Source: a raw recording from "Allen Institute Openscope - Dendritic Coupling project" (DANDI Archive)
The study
The authors image distal apical dendrites and the cell bodies below them in visual cortex of awake, head-fixed mice free to run, asking whether their coupling depends on how well visual input matches predictions. Mice were habituated to Gabor sequences and natural movies, whose patterns were later violated.

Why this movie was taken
It is one of many recordings, not chosen for its content and possibly uneventful. Female mouse 641331 (Rbp4-Cre;Camk2a-tTA;Ai93, 182 days old), lateromedial visual area; GCaMP6f in layer 5 pyramidal neurons, brighter when calcium rises. Two planes were filmed simultaneously by two-photon: left, nominal 60 µm, aimed at apical dendrites; right, nominal 320 µm, aimed at cell bodies. Contrast is fixed but set separately; a bright cell can ghost at the same spot in the other panel. Excerpt 0 to 39.56 s, 135 frames, about 0.3 s apart (two raw frames averaged, spatially smoothed, 3-frame running mean, so brief events are blurred); motion-corrected by the authors. Scale not recorded. Movies: 'Touch of Evil' forward 0.7-9.7 s, 'worms' forward then reversed 10.7-19.7 s, 'Touch of Evil' reversed 20.7-29.7 s, 'flower' forward 30.7-39.6 s; 1 s blanks between. Running speed was 0-2 cm/s.

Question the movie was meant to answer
Does calcium signal in either plane change during forward or reversed movies, and do the two planes change together?

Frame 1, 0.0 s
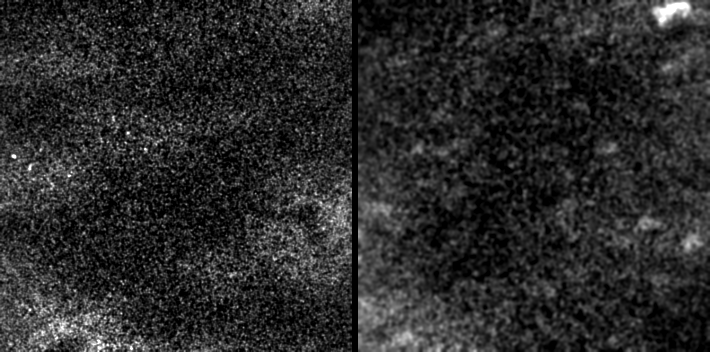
Layer 5 pyramidal neurons span the cortex: a cell body sits deep, and its apical dendrite climbs toward the surface to branch into a tuft. In other work, feedback axons contact the tuft while much feedforward drive arrives nearer the soma. Spikes and dendritic regenerative events open calcium channels, and GCaMP6f brightens as it binds that calcium, then fades over hundreds of milliseconds. The experiment compares tuft and somatic planes as familiar movies run forward or reversed, to see whether violated predictions change how the two compartments couple. Nothing here identifies which tuft belongs to which soma.

At this moment, before the first movie begins, the population looks mostly quiet. In the somatic plane one cell at the field's edge is far brighter than the rest, so it is either active or carries high resting calcium or much indicator; one frame cannot tell. A few others, including the two brightest patches in the close-up, rise only slightly above background, and most layer 5 cells are probably present but too dim to see. In the dendritic plane only a few small puncta, perhaps dendrites cut in cross-section, stand out from diffuse, noisy glow, probably out-of-focus neuropil. No branch is traceable, so weak tuft signals could easily be missed.

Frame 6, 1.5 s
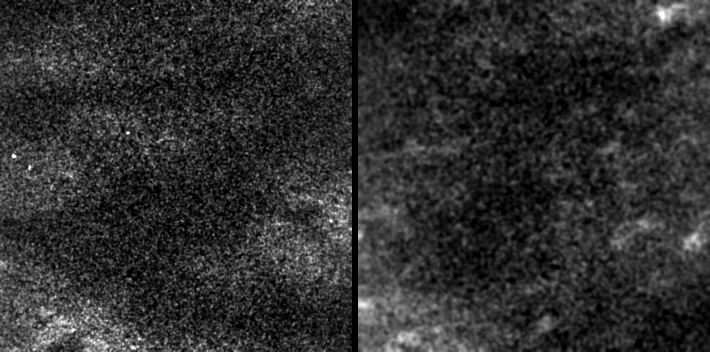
The brightest layer 5 cell is probably clearing calcium after a burst that began before the recording. Its signal shrinks and dims steadily across these 1.5 s while the cell at the opposite end of the same side holds nearly constant. That favours activity over a fixed excess of indicator, though slight tissue movement at the field edge could contribute. The decline starts before the movie, so the stimulus did not trigger it.

A second, previously invisible cell near the lower edge of the somatic plane brightens around 0.6 s, stays up through about 1.2 s and is fading by 1.5 s, as expected for a brief spike burst. Its rise falls close to movie onset at 0.7 s, but the running mean blurs the order, and one event cannot separate a visual response from spontaneous firing.

The dendritic plane shows no matching event: a few puncta persist and others flicker near noise. Somatic firing therefore has no detectable tuft counterpart here, which does not show the compartments are uncoupled.

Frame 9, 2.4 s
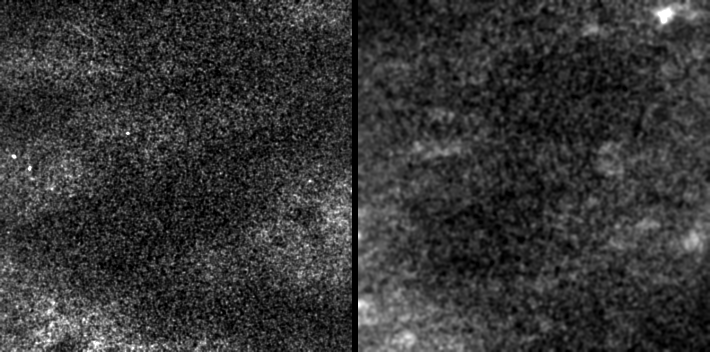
Layer 5 output is becoming slightly more active about 1.7 s into the movie, in a few scattered cells rather than the whole population. The brightest soma, near the field's edge, stays low until 2.1 s and then brightens sharply at 2.4 s, probably because a new burst of spikes opened its calcium channels. Meanwhile a rounded outline with a dimmer centre emerges around a dim mid-field patch. It could be one soma with GCaMP6f kept out of its nucleus, but it looks larger than the other bright cells and only its lower edge is gaining signal, so a second cell just below the patch may be starting to fire. The earlier transient cell near the lower edge is back near background, consistent with a brief burst.

Both planes also grow brighter all over from about 1 s. The gain is similar over tissue and over the dark areas between tissue patches, so it is probably stray light or scattered fluorescence, not calcium in particular cells, which must be judged against their surroundings.

In the dendritic plane, a short, thin process becomes faintly visible at 2.1 and 2.4 s, perhaps a tuft branch, near noise. In the lower corner another begins to sharpen at 2.4 s. Their parentage is unknown, and one pass cannot show movie locking.

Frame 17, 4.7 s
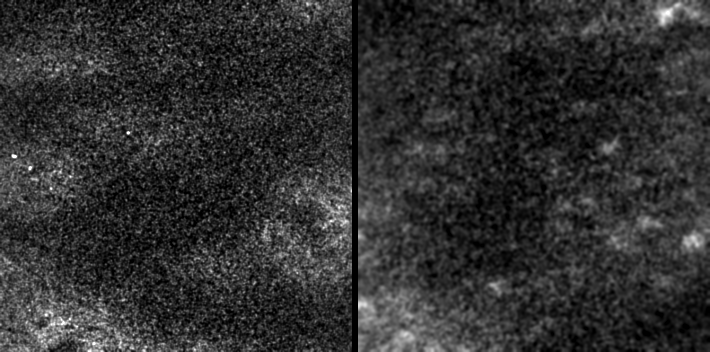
Layer 5 activity stays sparse and staggered, but one somatic flare now coincides with a clear event in the dendritic plane. The site just below the dim mid-field patch climbs sharply by 2.7 s, peaks near 3.0 to 3.2 s and is almost gone by 4.4 s, as expected when brief firing ends and calcium is cleared. The patch above it barely changes, so a separate neighbouring cell or adjoining process probably fired rather than the patch itself. A second small site, lower in the somatic plane, appears faintly at 3.8 s, peaks at 4.4 s and fades. The brightest soma peaks at 3.0 s and then dims, consistent with its burst ending.

In the dendritic plane, two short processes at the lower corner, one curved and one straight, brighten together from 2.4 to 2.7 s, hold to 3.2 s and are largely lost by 3.5 s. Neither spot flares in the somatic plane, so crosstalk does not explain them, and the dark outline beside them barely shifts. Tuft calcium is therefore the best reading, possibly in sister branches, although a small depth change cannot be excluded. They lie far across the field from the flaring cell, so its ownership of them is unproven, but the overlap is what coupled tufts and somata would produce.

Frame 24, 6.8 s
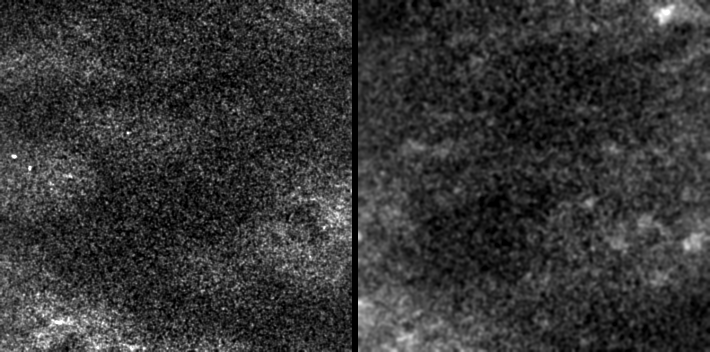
Layer 5 firing remains sparse, with separate cells turning on and off rather than the population rising together. The brightest soma regains signal by 5.9 s, is strongest around 6.2 to 6.5 s and eases by 6.8 s, probably reflecting renewed spiking followed by calcium clearance. A small site in the middle of the somatic plane, already bright at 4.7 s, fades over about a second, while another below it emerges faintly from 6.2 s. The two neighbouring dim patches stay near baseline, so drive is not shared across these cells.

In the dendritic plane, a short process near the persistent puncta is visible from 5.3 s, and a streak in the lower corner sharpens at 6.5 to 6.8 s. Local tuft calcium could explain both, but so could a slight depth change bringing branches into focus. The second follows the brightest soma's rise, yet this single loose sequence cannot establish coupling or a movie response.

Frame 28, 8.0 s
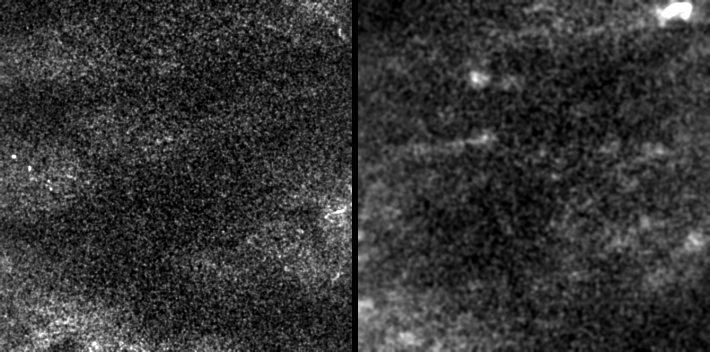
Several layer 5 neurons now become active within about half a second, the closest clustering of somatic-plane events so far, though most of the field stays quiet. A previously dark, compact site, probably a cell body, appears at 7.4 s and brightens through 8.0 s, when a fainter neighbour joins it. The brightest soma climbs again from 7.7 s and is strongest at 8.0 s. Below the new site, a thin process with a brighter end emerges at 7.7 s and is clear by 8.0 s, perhaps a basal or oblique dendrite filling with calcium as its cell fires. The staggered, progressive rises favour spiking over a single jump in focus.

In the dendritic plane, a beaded, thin branch in the upper corner is visible by 7.1 s, dips at 7.7 s and is bright at 8.0 s, as a second short segment nearby and processes at the side also gain signal. The branch is thin and nothing flares at that exact spot in the somatic plane, so this looks like tuft calcium rather than crosstalk. It lies close to the position of the brightest soma and rises with it, which is what coupling would look like. Its first rise precedes the soma's, however, and the lower-corner streak fades meanwhile, so parentage and a small depth shift remain open. This late in the movie, it is not an onset response.

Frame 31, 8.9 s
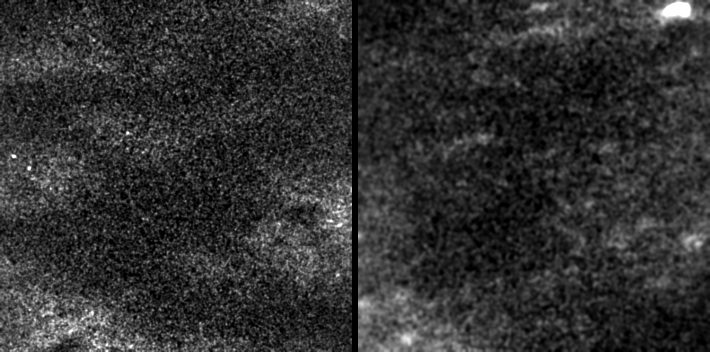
The clustered activity peaks in both planes and then subsides while the movie still runs, as expected when a bout of firing ends and calcium is cleared. In the somatic plane, the compact site dims steadily from 8.0 s. Its neighbour peaks later, near 8.3 s, and both are much weaker by 8.9 s, so the two cells were probably recruited in sequence. The thin process below is brightest from 8.0 to 8.6 s, then its bright end and middle weaken together, so nothing suggests that one part clears calcium faster. Another elongated process emerges near the upper edge from 8.3 s and weakens by 8.9 s, while the brightest soma is still high after peaking at 8.6 s, so this is not a plane-wide loss of signal.

In the dendritic plane, the beaded upper-corner branch and the short segment beside it are brightest at 8.3 to 8.6 s, weaken by 8.9 s and leave only a trace. Rising and falling with the somatic cluster over about a second fits calcium in tuft branches better than a lasting change of focus. A brief depth shift is still possible, and no branch can be followed to a cell body, so this is good evidence for simultaneous activity but not proof of coupling within one neuron.

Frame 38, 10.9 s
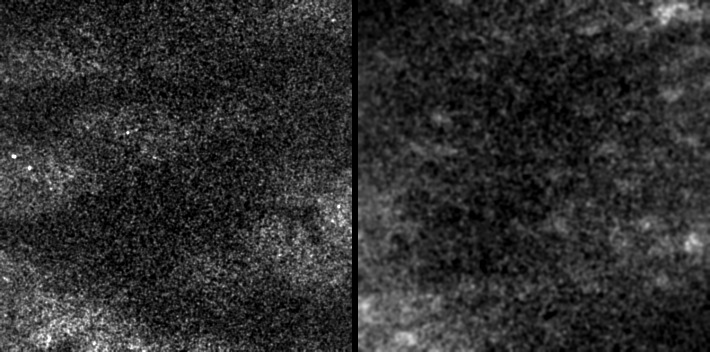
The most active layer 5 neuron is returning toward rest, probably because its spiking has slowed and calcium is being cleared. Its signal falls from 9.2 s and is much weaker by 10.9 s. The fall begins before the movie ends at 9.7 s, so the blank did not start it. A small mid-field site flares at 9.4 to 10.0 s and is gone by 10.6 s, two sites near the upper edge brighten at 10.0 to 10.3 s and then fade, and a compact site appears in the close-up by 10.0 s and persists. Sparse firing therefore continues across the end of the movie and into the blank, without visual motion to drive it.

The thin process loses its bright end and its middle by about 10.0 s, as expected when calcium is cleared along the whole length. The faint patches still visible along its line were there before it lit up.

In the dendritic plane, the branches that lit in the upper corner are gone, dark gaps partly fill in and the side processes change outline while two puncta hold, which suggests some movement in depth. No clear tuft event accompanies the somatic decline, and 0.2 s into 'worms' is too early to judge a response.

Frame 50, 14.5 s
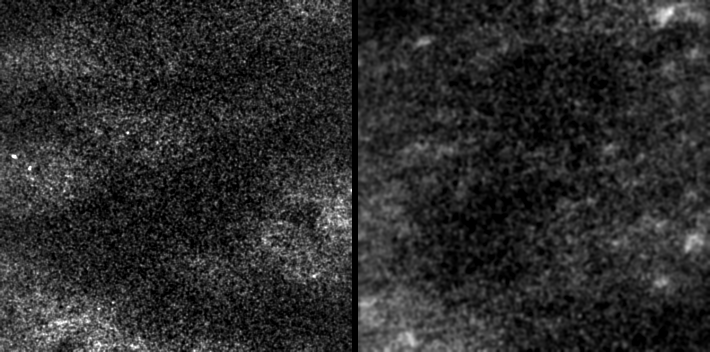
Layer 5 cells fire in a cluster just after 'worms' begins, and tuft branches brighten with them. In the somatic plane, the compact site already present during the blank, a site near the side edge, an elongated mid-field site and one beside the upper-edge soma climb by 11.2 s, about half a second after onset, and peak near 11.5 to 11.8 s. A thin process near the lower corner appears with them. The upper-edge soma itself keeps fading, so these are separate sources. Most fall back by 12.4 s and the compact site is nearly gone by 13.3 s, as expected for brief spiking followed by calcium clearance. Shared visual drive could explain the timing, but the compact site was active before onset and one presentation cannot exclude spontaneous firing. Later, a site near the upper edge flares alone at 14.2 s and one near the lower edge gains signal by 14.5 s.

In the dendritic plane, an oblique process at the side edge and a streak in the lower corner brighten together by 10.9 s. The first peaks at 11.2 s and is lost by 12.1 s, while the streak lingers past 12.4 s. Neither lies where a soma flares, so tuft calcium is more likely than crosstalk. With the somatic cluster it is one of the clearest moments of joint activity, though a depth shift and unknown parentage prevent a claim of coupling. By 14.5 s dark gaps and side processes have changed again without a matching somatic cluster.

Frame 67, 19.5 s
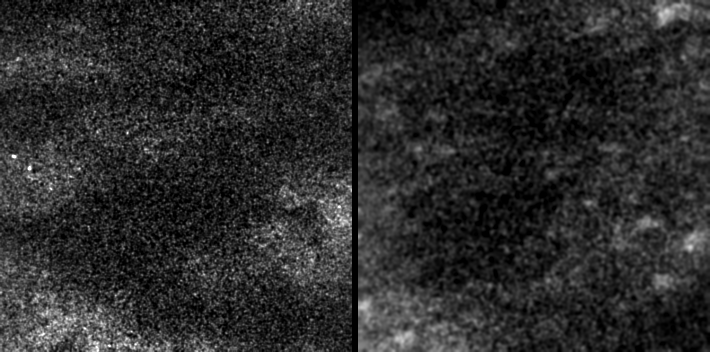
Layer 5 activity stays sparse through the rest of 'worms', and neither plane shows a shared cellular response although the clip runs backward in its later part. The clearest event is a small mid-field site in the somatic plane. It starts to rise at 18.0 s, flares at 18.3 to 18.6 s and has returned to its dim pair of patches by 19.5 s. A brief spike burst with calcium cleared within about a second would explain this, although the source could be a soma or a passing dendrite. A site below the steady cell fades after 15 s, is lost around 16.8 to 17.1 s and returns from 17.7 s, staying up to 19.5 s, while its neighbour is clear at 16.2 s. They may be firing independently, or shifting in depth.

In the dendritic plane, the dark gap beside the side processes wavers without a steady trend, clearest near 15.9 and again near 18.3 s, while the puncta hold. Small depth movements or noise would explain this. No branch brightens with the somatic flare, so this event has no detectable tuft counterpart. In other work on layer 5 cells of primary visual cortex, about 40% of somatic events failed to reach the tuft at a detectable level [PMC6974354]. One isolated flare cannot establish a response to reversal.

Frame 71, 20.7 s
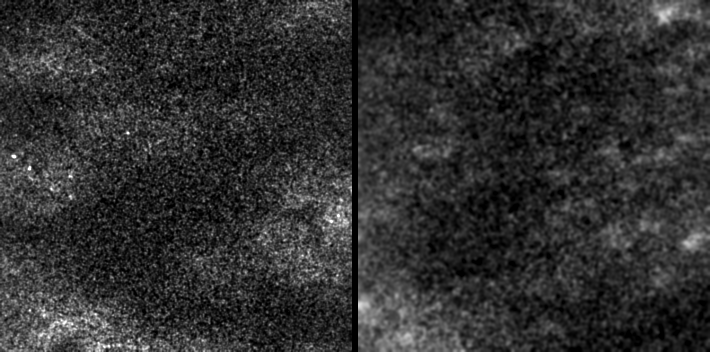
Layer 5 activity ebbs slightly in one neighbourhood as 'worms' gives way to the blank, rather than the whole population falling silent. The lower site near the steady cell is bright at 19.5 s, smaller at 19.8 s and only a faint haze from 20.1 s. A compact site nearer mid-field holds until 20.1 s, dims by 20.4 s and is lost by 20.7 s. These staggered losses would fit separate cells or dendrites clearing calcium after spiking, and the fading could reflect lost visual drive. However, one offset cannot show that, and the steady cell stays bright throughout. A small site near the upper edge flares around 20.1 s and then fades, so sparse activity continues without a movie.

In the dendritic plane, the dark gap beside the side processes stays faint and little changed from 19.5 to 20.4 s, so no fresh depth shift is needed to explain the somatic-plane losses. Extra puncta appear faintly near the persistent ones by 20.7 s, close to noise and just as reversed 'Touch of Evil' starts, too early to be called a response.

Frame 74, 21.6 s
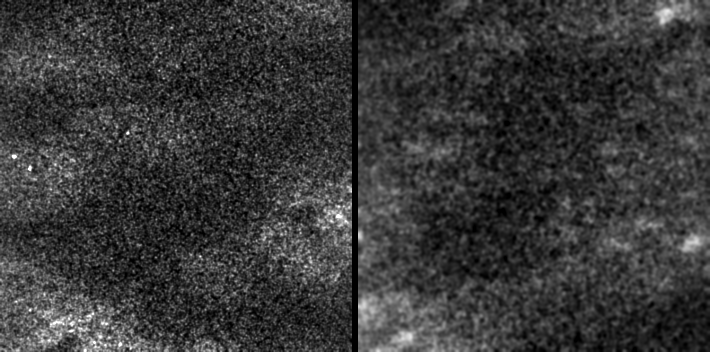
Layer 5 neurons show no shared response in the first 0.9 s of reversed 'Touch of Evil'. The steady cell and the bright soma near the upper edge hold their signal, and the two dim patches beside the steady cell persist with slightly altered outlines. The haze below the steady cell stays near background, probably because residual calcium has cleared or the source has left focus. A compact site near the lower corner becomes more distinct by 21.3 s and stays so, perhaps because one cell is firing modestly; a neighbouring patch at the edge weakens, so a small shift in tissue could also contribute. Both planes do brighten all over, but the rise began late in the previous clip and continued through the blank. It is similar over tissue and the dark areas between tissue patches, so it is not a cellular response to onset.

In the dendritic plane, the extra puncta stay weak and close to noise while the persistent ones hold, so they mark no clear tuft response. The dark gap beside the side processes is clear at 21.3 s as the lower-corner structures change outline, which again favours depth movement over tuft calcium.

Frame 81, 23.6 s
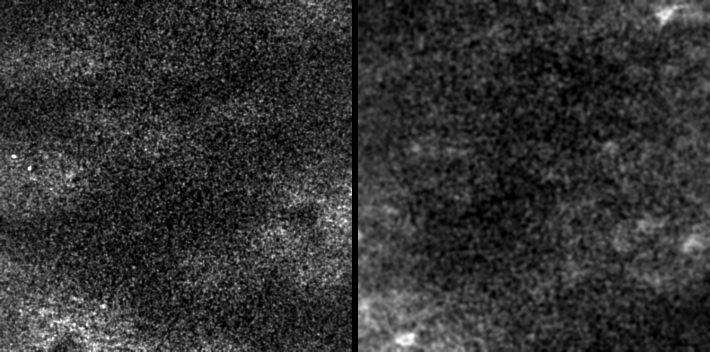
Layer 5 activity stays sparse and mixed in direction 1 to 3 s into reversed 'Touch of Evil', while the dendritic plane is unusually active. A compact site near the lower corner of the somatic plane brightens from 23.0 s, peaks near 23.3 s and is still bright at 23.6 s, as renewed spiking would produce. The site below the steady cell returns by 21.8 s, is clear at 22.1 to 22.4 s and is a faint haze from 23.0 s, probably a brief burst followed by calcium clearance. The steady cell softens and dims modestly from 22.4 s, while the two patches beside it merge into a rounded outline with a dimmer centre by 23.6 s.

In the dendritic plane, a thin, straight process beside the dark gap and a second one near the side edge rise together from 21.8 s, peak at 22.4 s and fade, the first by 23.3 s. Lower-corner processes are also sharp at 21.8 to 22.1 s, and a small spot there brightens at 23.0 to 23.6 s. Parallel rise and fall over about a second fits tuft calcium, but so many structures sharpening in two regions at once, with the dark gap clearest at 22.4 s, could also mean a shared depth shift. Only the site below the steady cell peaks with the straight processes, so coupling remains unproven.

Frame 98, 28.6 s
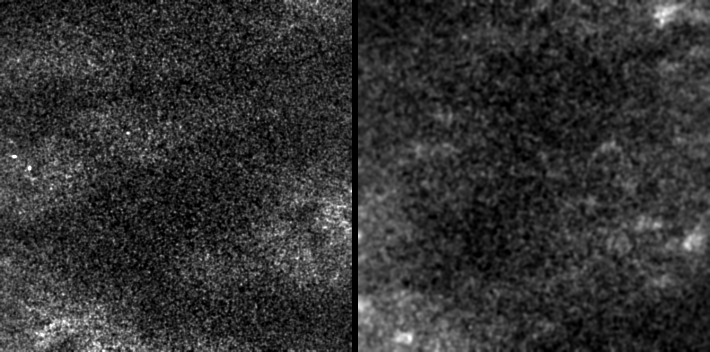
Layer 5 activity remains sparse through most of reversed 'Touch of Evil', with separate sites rising and fading and no shared change across the somatic plane. The compact site near the lower corner has lost most of its signal by 24.5 s, as expected when a brief burst ends and calcium is cleared; it partly recovers at 26.9 s, weakens, then rises again at 28.3 to 28.6 s. A site near the upper edge, close to where one flared during an earlier blank, is strong at 25.4 to 25.7 s and fades over about two seconds. A neighbour nearer the side edge follows, peaking at 26.6 s. The steady cell dips until 24.2 s, then jumps well above its usual level from 25.1 to 25.7 s before settling, which looks like a small transient of its own rather than a simple return to baseline. A thin, curved rim near mid-field at 28.6 s may outline another soma, but focus could reveal it too.

In the dendritic plane, a spot near the side fades by 24.5 s, the persistent puncta hold, and an extra one comes and goes near noise. The dark gap is clearest around 26.6 s and softer from 27.5 s, suggesting slight depth movement. No tuft event accompanies the somatic flares between 25 and 27 s, so this interval offers no evidence of coupling.

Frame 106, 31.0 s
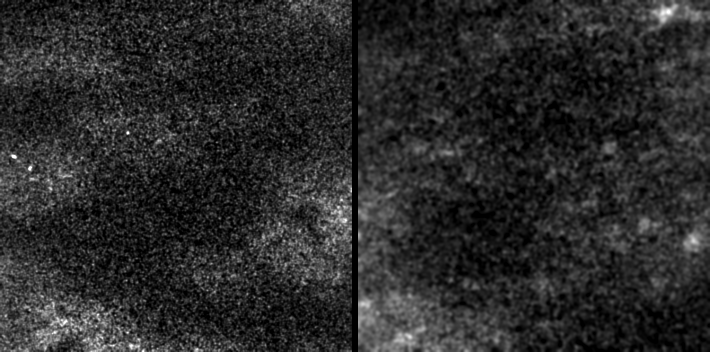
A few layer 5 sites become active together as reversed 'Touch of Evil' ends, then settle during the blank. In the somatic plane, an elongated mid-field site and a patch near the edge facing the steady cell rise from 29.2 s and are clear at 29.5 s, just before the movie stops at 29.7 s. The upper-edge soma and the steady cell also gain signal modestly, highest at 29.5 s. All weaken after 29.8 s, and the first two are lost or only haze by 30.7 s, as expected for brief spiking followed by calcium clearance. Because the rise starts before the screen goes blank, offset did not trigger it. The compact lower-corner site dims from 29.2 s, so cells are again changing in opposite directions.

In the dendritic plane, extra puncta join the persistent ones at 29.5 to 30.1 s and then weaken. They are close to noise, so the overlap with the somatic rise is weaker evidence for joint activity than the branch flares seen earlier. The curved rim seen at 28.6 s disappears as these sites emerge, so a shared depth shift remains plausible. The steady cell is back to its usual level by 31.0 s, with no clear response yet 0.3 s into 'flower'.

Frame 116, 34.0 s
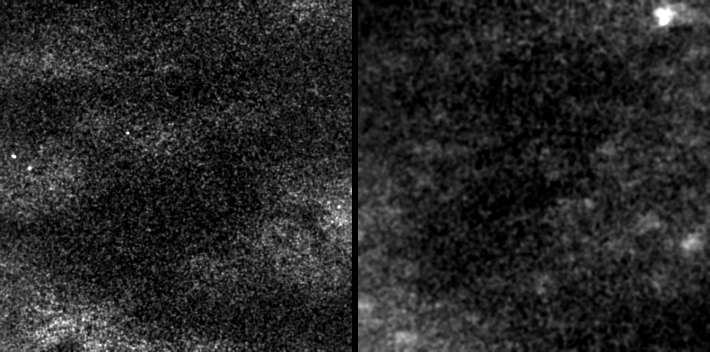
The most active layer 5 neuron probably fires a new burst about 3 s into 'flower', while the population around it stays sparse. Its signal is fairly level through 33.7 s, then by 34.0 s the upper-edge soma is much brighter and more compact. Calcium entry during spiking fits this jump. The dark gap in the dendritic plane is softer around 33.7 to 34.0 s, so a depth shift may add to it, but the steady cell does not brighten. The same soma has flared at varied times in other clips, so this delayed rise is weak evidence for a response to 'flower'.

Closer to onset, a small site near the lower edge rises from 31.0 s, is brightest at 31.6 to 31.9 s and is gone by about 33 s, as a brief burst would be. A site near the side edge brightens weakly at 31.6 to 32.2 s; the same place flared more strongly just after 'worms' began, so it may respond near clip onset, but it showed nothing similar after the two 'Touch of Evil' onsets. The elongated mid-field patches fade gradually to near background.

In the dendritic plane, the puncta hold and no branch clearly rises with the soma by 34.0 s, so this burst has no detectable tuft counterpart so far.

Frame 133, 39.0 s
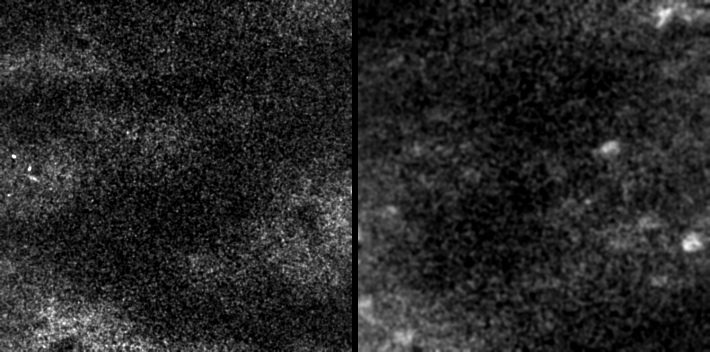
Two layer 5 neurons probably fire nearly together late in 'flower', the clearest pair of somatic flares so far. The steady cell jumps at 37.5 s and peaks at 38.1 s; the dim mid-field site follows by about 0.3 s, peaking at 38.4 s. Both are falling by 39.0 s but remain above their earlier levels, as expected when a burst ends and calcium is being cleared. The patches between them do not brighten and the upper-edge soma keeps declining, so calcium entry explains this better than a shared focus shift. Earlier, the upper-edge soma peaks at 34.2 to 34.5 s, and another site near the upper edge flares at 34.8 s and is nearly gone by 37.5 s, so firing is still staggered.

In the dendritic plane, a spot at about the upper-edge soma's position brightens at 34.2 to 34.5 s, so crosstalk from that cell may explain it. Later, a short process beside the persistent puncta steps up at 37.5 s, in the same frame as the steady cell, wavers at 38.4 s and is strong again by 39.0 s. A small spot nearby is up at 37.2 to 37.8 s. Tuft calcium could explain this matched timing, but the process lies on the opposite side of the field from the steady cell, its parentage is unknown, and it lasts longer than either soma's flare. At about 7 s into the clip, this is not an onset response.

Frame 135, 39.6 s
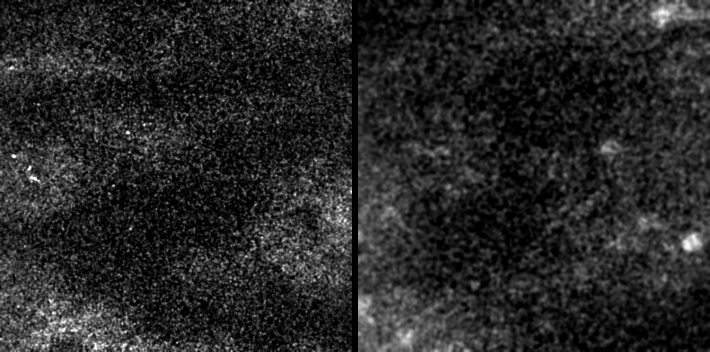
The paired burst is ending unevenly: the mid-field layer 5 neuron loses signal while the steady cell stays bright. The mid-field site dims steadily from 39.0 to 39.6 s and ends as a faint rim around a darker centre. This fits a soma clearing calcium, with GCaMP6f kept out of its nucleus. The steady cell stops falling and gains slightly, perhaps because it fired again or for longer, so the two cells were probably not driven identically. A small spot below the mid-field site also sinks into haze.

In the dendritic plane, the short process beside the persistent puncta is at its brightest at 39.3 s and still so at 39.6 s, while the mid-field soma fades. Either this tuft branch belongs to another neuron, such as one outside the field, or its calcium outlasts the somatic signal. Extra specks appear, but the last frame is grainier, probably from less averaging, so they are not secure.

Across the excerpt, sparse somatic firing is the best-supported signal, with a few brief brightenings of thin tuft processes, several of them during somatic bouts. No shared cellular response to forward or reversed clips appears, and coupling within single neurons remains unresolved.

